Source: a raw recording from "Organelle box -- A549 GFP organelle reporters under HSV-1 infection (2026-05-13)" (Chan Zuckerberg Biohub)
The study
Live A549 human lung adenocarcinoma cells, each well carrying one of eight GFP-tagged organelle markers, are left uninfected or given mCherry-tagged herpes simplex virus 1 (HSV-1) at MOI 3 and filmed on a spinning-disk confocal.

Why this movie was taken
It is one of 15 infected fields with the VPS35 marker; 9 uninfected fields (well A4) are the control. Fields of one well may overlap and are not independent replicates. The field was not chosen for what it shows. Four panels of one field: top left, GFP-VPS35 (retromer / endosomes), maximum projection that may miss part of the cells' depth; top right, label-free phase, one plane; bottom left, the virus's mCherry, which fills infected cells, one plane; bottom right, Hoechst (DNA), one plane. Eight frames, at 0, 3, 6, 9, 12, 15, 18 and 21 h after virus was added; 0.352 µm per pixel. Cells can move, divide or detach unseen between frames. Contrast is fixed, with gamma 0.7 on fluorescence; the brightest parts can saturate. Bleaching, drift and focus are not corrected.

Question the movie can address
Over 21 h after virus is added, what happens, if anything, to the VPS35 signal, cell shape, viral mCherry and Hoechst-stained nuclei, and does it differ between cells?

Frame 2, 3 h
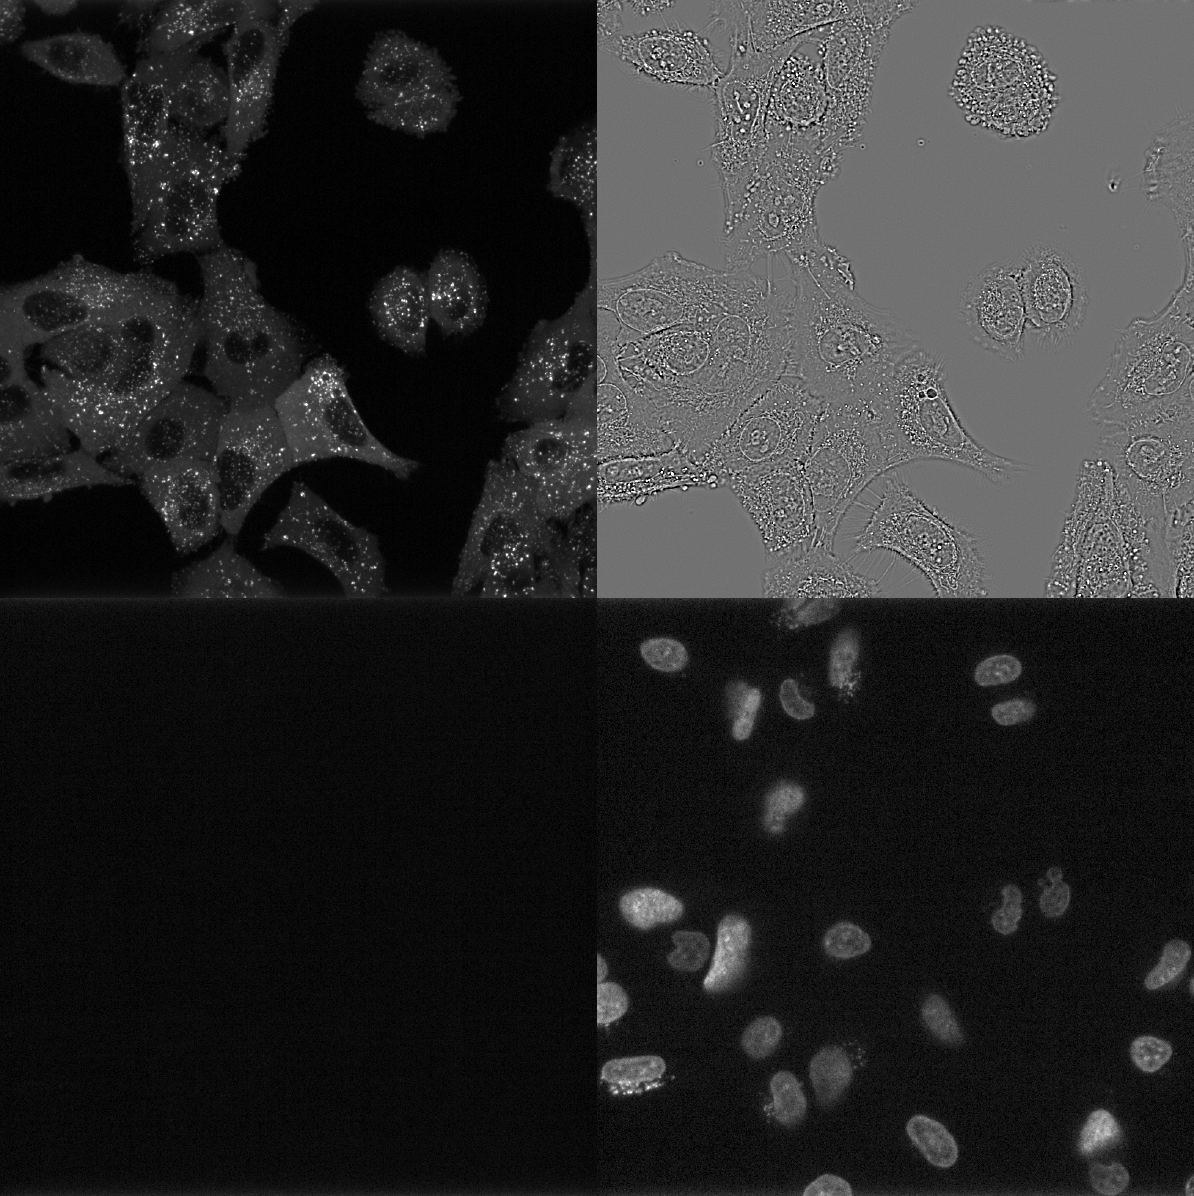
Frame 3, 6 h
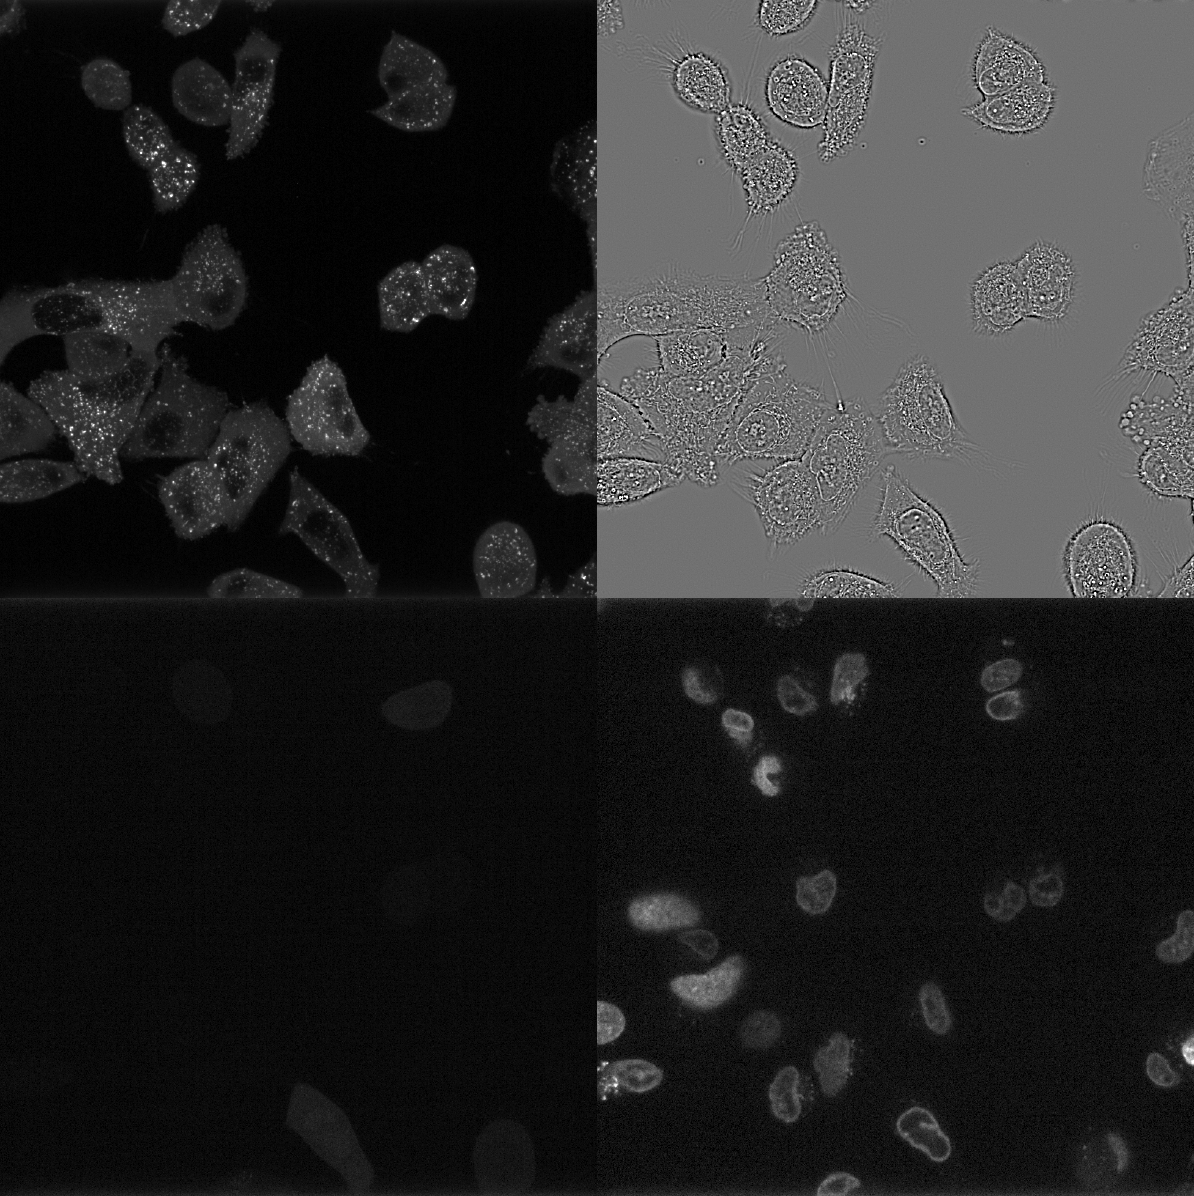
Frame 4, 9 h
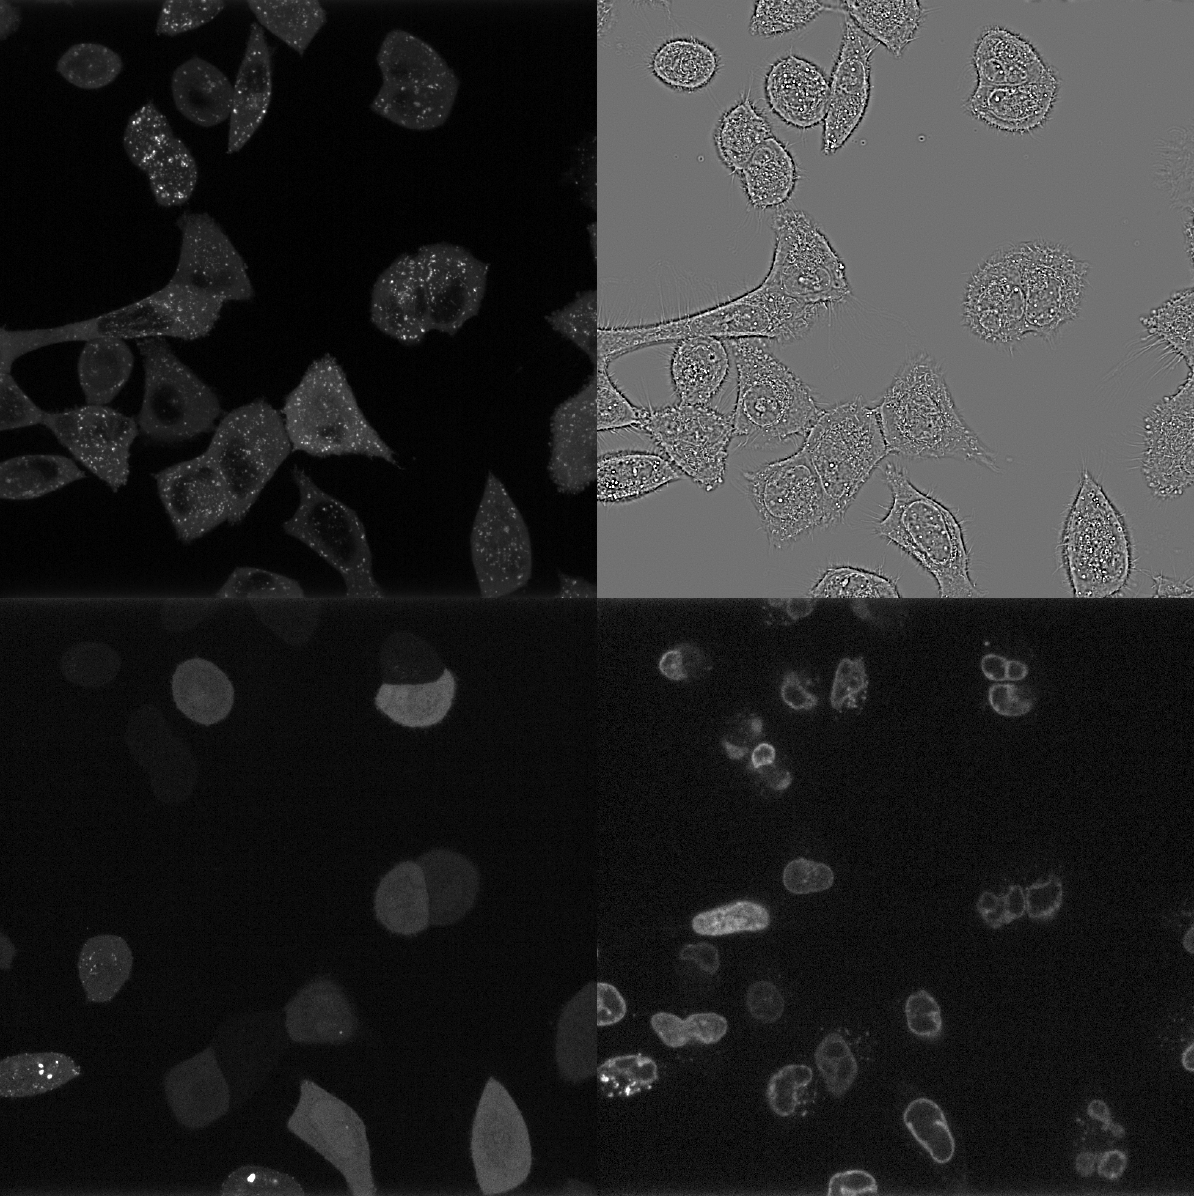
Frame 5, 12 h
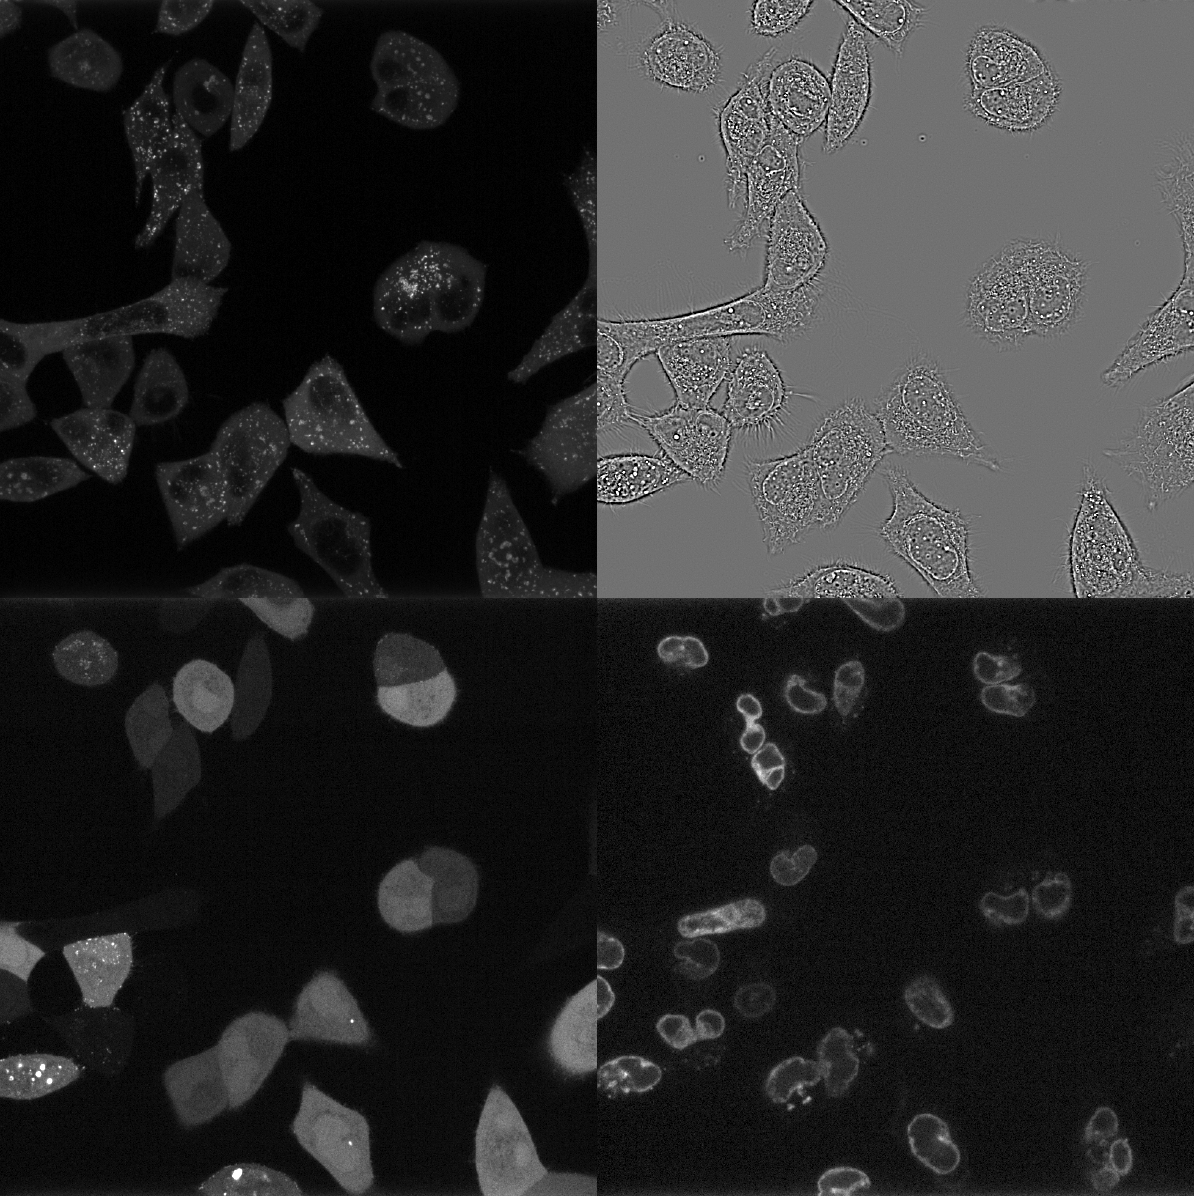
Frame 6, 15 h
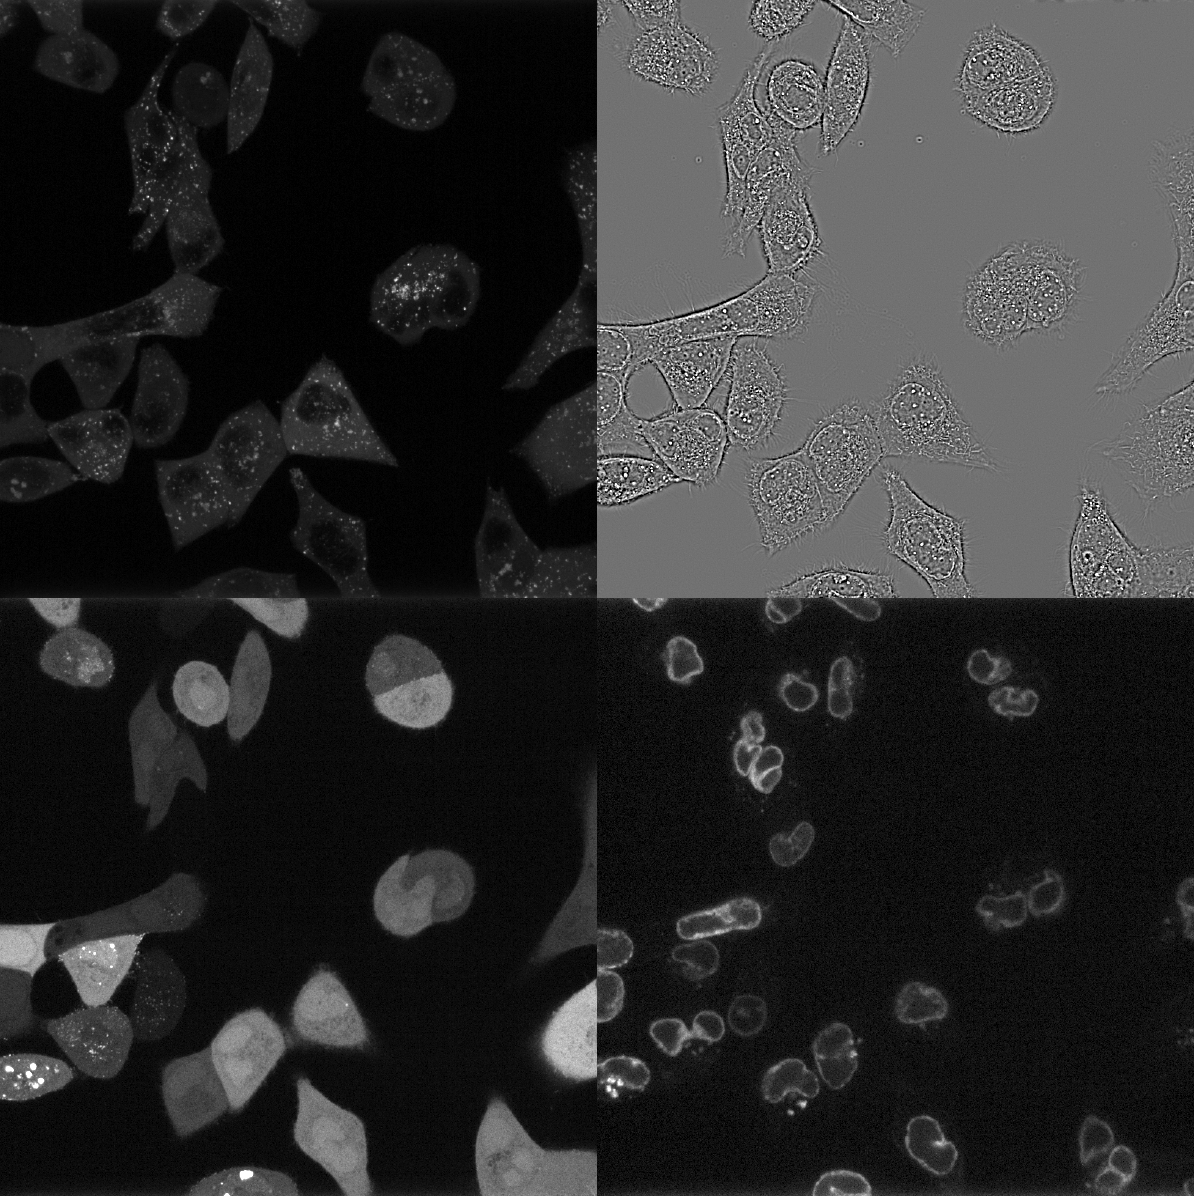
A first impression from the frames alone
The sheet contracts together while reporter onset is staggered, and some cells later re-spread while expressing. Seen: between 3 and 6 h most cells pull in and cell cover drops from about 47% to 30%, although only a few are faintly mCherry-positive and reporter onset runs from 6 to 18 h. The upper-left pair, the small granular cell and a cell that rounded at 12 h later flatten again while mCherry rises. Inference: contraction may follow a trigger shared more evenly than reporter expression, such as entry, tegument proteins, immediate-early products, soluble signals or loss of neighbour tension, while re-spreading suggests a transient signal rather than irreversible collapse. Uninfected fields spread over the same hours, but only one well represents each condition.

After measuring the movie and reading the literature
Some infected cells shrink before viral reporter appears
After herpes virus was added, many lung cells in this field pulled in their edges between 3 and 6 h, 6 of 10 outlined cells doing so before any red viral reporter was seen, and about half of the contracted cells later spread again as the reporter brightened; the timing was not shared by all cells or fields.

The tests that would settle this (10-min imaging, mock inoculum, inactivated virus, translation block) cannot be run on the record, and a correlation of 6-h cell area with reporter level came out null. What follows is a description with an inferred cause.

Seen. Cell cover in this field falls by about a third between 3 and 6 h, in both GFP and phase, with retraction fibres and no clear loss of nuclei. Of 15 cells with usable outlines, 9 lost at least 20% of their footprint. Of the 10 with no reporter visible at 6 h, 6 had already lost 20%; 4 had not. Reporter-positive cell area climbs from 13% at 6 h to 54% at 9 h and 93% at 18 h. Six of 12 contracted cells later re-spread by at least 25%, including the upper-left pair (666 to 1,073 um2) and the small granular cell (305 to 572 um2), while mCherry rose; at least four stayed small.

'Together' is not supported. Three other infected fields of the well contract mainly at 3-9, 6-9 and 6-12 h; two uninfected fields only spread. Inside the main field N contracts at 9-12 h and K rounds by 18 h, after its reporter is on. The field order may reflect cell density, since the earliest field is the sparsest.

Contraction before reporter is weaker than it looks. Four of the six early contractors turn positive by the next frame, so reporter below the detection floor could explain them. Only J suggests a long delay (about 12 h), and its identity between 3 and 6 h is inferred. At 9 h reporter-negative cells in B4_6 had also shrunk (718 to 456 um2 per nucleus).

Could imaging have made it? Dimming and projection cannot explain the cover loss, because single-plane phase shows it too. The single-plane mCherry, its detection floor and 3-h spacing could have produced part of the apparent delay. They also bias the positive/negative footprint comparison, which I have dropped.

Best account: ordinary HSV-1 rounding (PMC10317221) set off cell by cell, with the known spread of onset (PMC5671993). Which step triggers it is untested; neighbour tension may add to it, though two isolated doublets also shrink by about 24%. One well per condition means a well effect is not excluded. The nearest opened paper, PMC6249643, reports shrink-and-recover for vaccinia but not HSV. What is left as possibly new is partial re-spreading during rising expression in 6 of 12 cells of one field.

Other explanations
1. Fixed short delay from each cell's own expression, reporter merely below the detection floor (mCherry maturation, one plane): fits 4 of 6 early contractors; J (about 12 h, one cell, identity inferred) and K do not fit. About 15%, overlapping with the best explanation.
2. One field-wide trigger (soluble factor or inoculum): against, fields of one well start up to 3-6 h apart. For, the null area-reporter correlation. About 10%. Field order is confounded with density: B4_11 is the sparsest (cover 0.57 at 0 h against 0.71-0.85), so density, or more virus per cell, could set the order.
3. Loss of neighbour tension: for, the upper island (A, C, D/E) loses 33-60%, more than the isolated doublets; against, 2 of 2 isolated doublets (F/G 1062 to 806, H/I 1138 to 862 um2) still shrink about 24%. About 7% as main cause.
4. Well or handling effect: one well per condition, no mock statement in the record. About 6%.
5. Artefact of dimming, focus or detachment: about 2%.
Re-spreading: re-attachment, or migration and neighbour contact; cause unknown.

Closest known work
Nearest opened: PMC6249643 (passages read): live HSV-1-GFP in HeLa, MOI 10, cytopathic effect from 8-10 h; shrink-and-recover volume cycles in vaccinia but not HSV; cites early rounding then flattening for vaccinia. Same: live shape change. Differs: reversibility is for another virus, and its HSV result (no volume oscillation) speaks against a general reversible HSV effect, though footprint is not volume.
PMC5671993 (passages read): mCherry HSV-1, MOI 5, onset varies by more than 3 h between cells. Same: staggered onset. Differs: no shape result in passages read.
PMC10317221 (passages read): rounding and loss of contacts is the classical HSV-1 effect; absent in fibroblasts with a VP22-deleted virus that shuts off late translation. Differs: about 20 h, fibroblasts; points to late protein synthesis, against a pre-reporter start.
PMC8500954 (passages read): HSV-1 raises RhoA activity and contractility at 12 h in trabecular cells; ROCK inhibitor reverses it. Differs: cell type, no single-cell timing.
PMC11496782 (passages read): JEV, not close.
Left as new: only the order of footprint loss and reporter in a few cells, and re-spreading in 6 of 12.

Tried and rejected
Watershed areas at 0-3 h inside the sheet failed; hand outlines or area per nucleus used instead.
Positive/negative footprint per nucleus: positive smaller in 4 of 4 fields at 9 h (331/632, 373/456, 351/726, 489/698 um2), in 3 of 4 at 12 h (B4_6 reversed, 476/367) and 2 of 4 at 15 h (B4_6 526/466, B4_3 490/371 reversed, few negative nuclei). It is also biased: mCherry is one plane and GFP a projection, so thin reporter-dim rims of positive cells are counted as negative area. No longer used as evidence for a link to reporter.
Per-cell correlation of 6-h area with reporter: null, and it ignores starting size and includes some poorly outlined cells.
Reporter threshold +2: false positives up to 0.16 of cell pixels in an uninfected field; +3 or +5 used.
Exact delay: impossible at 3-h spacing. Field-level re-spreading: small (main field 0.360 to 0.388, back to 0.371; B4_3 phase 0.664 to 0.714, 12-21 h).
Searches for immediate-early or UV-inactivated-virus rounding found nothing on point; the last was refused, so the literature check is incomplete.

